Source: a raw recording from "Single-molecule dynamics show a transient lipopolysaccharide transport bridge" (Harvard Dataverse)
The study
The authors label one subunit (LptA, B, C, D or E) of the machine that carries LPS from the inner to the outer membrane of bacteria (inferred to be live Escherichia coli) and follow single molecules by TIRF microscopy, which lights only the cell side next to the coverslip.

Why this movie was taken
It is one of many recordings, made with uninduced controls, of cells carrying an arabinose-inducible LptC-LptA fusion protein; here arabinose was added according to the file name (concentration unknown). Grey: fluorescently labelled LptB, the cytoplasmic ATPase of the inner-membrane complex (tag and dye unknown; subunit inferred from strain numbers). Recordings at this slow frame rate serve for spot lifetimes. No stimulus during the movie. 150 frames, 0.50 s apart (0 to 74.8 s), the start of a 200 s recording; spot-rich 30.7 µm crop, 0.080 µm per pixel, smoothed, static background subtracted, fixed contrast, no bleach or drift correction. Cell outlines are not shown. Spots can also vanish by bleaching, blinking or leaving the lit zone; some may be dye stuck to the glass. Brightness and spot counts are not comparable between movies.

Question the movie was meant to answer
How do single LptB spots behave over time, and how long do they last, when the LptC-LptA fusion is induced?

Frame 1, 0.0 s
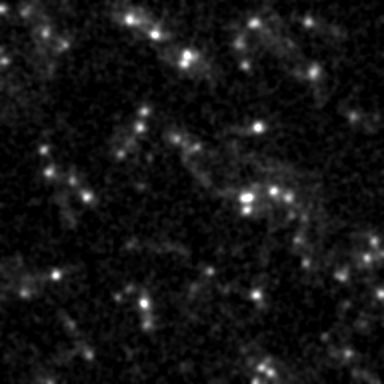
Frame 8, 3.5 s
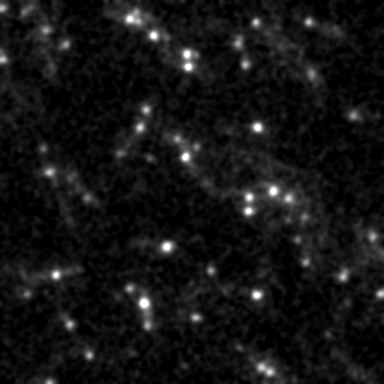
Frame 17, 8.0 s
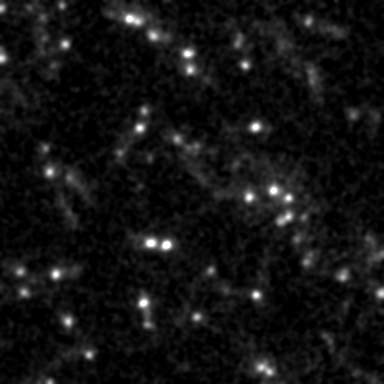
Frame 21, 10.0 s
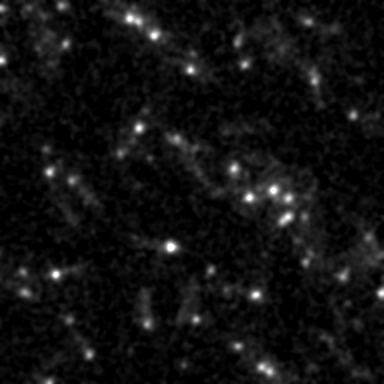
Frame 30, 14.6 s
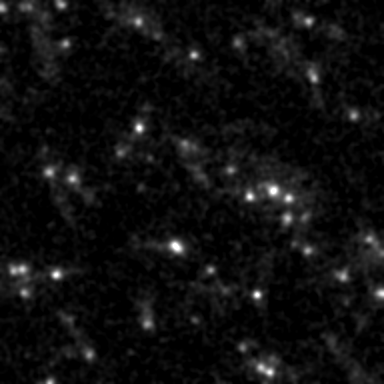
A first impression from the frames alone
A long-used holding site is refilled after about 25-30 s empty, and the newcomer shifts into the old position. Seen: LptB is held here from 0 to about 30 s, then mostly haze and weak signal remain. LptB gathers again near this end from about 57 s. At 59.7 s it lies about 0.3 µm from the old site; by 61.7 s it is within about 0.1 µm of the old site, and it stays near there to 74.8 s. Earlier notes recorded the late capture and its shift, but not that the shift ends at the earlier site. Inference: this is too long a gap for simple quick rebinding and suggests a persistent anchor such as an LptD-LptA bridge, or a pole-like geometric trap. Rebinding of the original LptB is not required.

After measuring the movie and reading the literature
LptB parks again near one spot after gap
In one bacterium, a parked LptB spot vanished in a single frame, and about 25-30 seconds later an LptB spot slid half a micrometre along the cell and parked within about 0.1 micrometre of the same place, but across six movies such returns were no commoner than chance, so a waiting anchor is not shown.

This is one event in one cell. The test it most needed, whether LptB returns to an old holding place more often than chance, came out against a preferred site: 5 of 43 next holds in six movies fell within 0.2 µm of the earlier one, with 3.5 expected from where brief spots fall (p = 0.25). The other decisive test, a second colour on LptD or LptE, cannot be run here.

What is seen is clear. A labelled LptB spot sits still for the first 31 s and goes out between two frames, as bleaching would look, though release is possible at 0.5 s per frame. The place stays dark for about 25 s. At about 56 s signal brightens half a micrometre up-cell, slides along the cell and reaches the old place at 61-62 s. The first reader was right on this. But the newcomer then overshoots to about 0.2 µm for 5 s before resting 0.05-0.09 µm from the old position, and the place is not evidently the cell tip. Slow shifts are ordinary: 17 of 41 late holds in this movie creep more than 0.15 µm.

What is untested is identity and cause. A dark place is not an empty place, since bleached or unlabelled LptB could have stayed bound. A weak neighbour spot is present through the gap and the arrival begins beside it, so a neighbour moving over is the simplest reading; the same molecule returning is possible. The 0.5 µm travel argues against one stuck, blinking dye.

Could processing have made it? The display is a smoothed, enlarged crop with one fixed background and contrast; these cannot switch one spot off and slide another in. Smoothing does limit the separation from the neighbour, the fixed background was not corrected for bleaching, and the references disagree by up to about 1-2 px (one isolated spot is steady, two others shift), so the last 0.1 µm should not be over-read. The excerpt ends at 75 s of 200 s, so the second hold's end is not seen.

Returns within 0.2 µm occurred in 3 of 5 other movies, including both uninduced controls, but only other6 is equally clean, and it may be blinking. Nothing here depends on the fusion.

The source paper could not be read. The nearest opened paper finds LptD all round the cell and docking points not limiting; confinement to 0.2-0.3 µm is known for other E. coli membrane proteins. A lasting bridge stub remains possible at about 12%.

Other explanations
1) Persistent outer-membrane anchor (LptD-LptA stub) recapturing LptB: about 12%. For: final position within 0.1 µm. Against: overshoot of about 0.2 µm for 5 s; no excess of returns over chance; a return also seen uninduced; PMC11898776 argues that outer-membrane docking points are not limiting. The decisive test, a two-colour LptD/LptE label, cannot be run on these data.
2) Same molecule moved to the dim neighbouring place, partly out of the lit zone, and came back: about 15%. For: weak spot 0.45 µm away from f64, and the bright arrival begins there. Against: that place was similarly bright earlier (r = 2 px mean 96 at f48-57, 80 at f61-63, 89 at f64-66), and the f58-63 minus f64-69 difference is a compact loss with no gain there.
3) Local preference of other origin (membrane domain, wall mesh, curvature), without an Lpt stub: about 8%. A pole trap in particular is disfavoured, since the visible haze continues beyond the site.
4) Blinking of one stuck dye: about 3% here because of the 0.5 µm travel over about 5 s; a serious rival for other6, which switches on in one frame at the same point.
5) Drift or cell movement: about 2% as cause; it adds at most about 0.08 µm.
'Too long for simple rebinding' does not follow: a bleached or unlabelled LptB may have sat at the dark site.

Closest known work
Nearest opened: PMC11898776 (passages). Bulk LPS transport in E. coli; LptD is present all round the cell and docking points appear not limiting. Same: asks where bridges form. Differs: no single-molecule return to one site; it argues against a rare anchor.
PMC5147803 (opened, passages): single FepA and TonB molecules confined to radii of 0.18 and 0.27 µm in live E. coli. Same: confinement on the scale seen here. Differs: other proteins, no dark-then-refilled place.
PMC10842706 (source, could not be opened): content on refilling unknown.
PMC9769973 (not opened, abstract): Yersinia secretion ATPase with stationary and mobile pools; no return to one site in the abstract.
Flagellar stator exchange at a fixed motor is a known kind of refilling by general knowledge only; a check gave no direct paper.
Left as new: one LptB trajectory that ends near an earlier hold; no new mechanism.

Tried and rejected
Pair counting gave 9 of 49 pairs within 0.2 µm against 3.7, but it counted one old hold several times and counted the discovery event itself twice (f116-125 and f126-150); with one event per old hold the excess disappears. An earlier version with a loose gap rule counted flickering dim spots as refills. The a check apertures were on wrong coordinates (panel header) and are not used. The three-spot fit is poorly constrained during f1-63, where the neighbour merges with the main spot; difference images were used. A shift after arrival is not special: 17 of 41 late holds in this movie creep more than 0.15 µm.

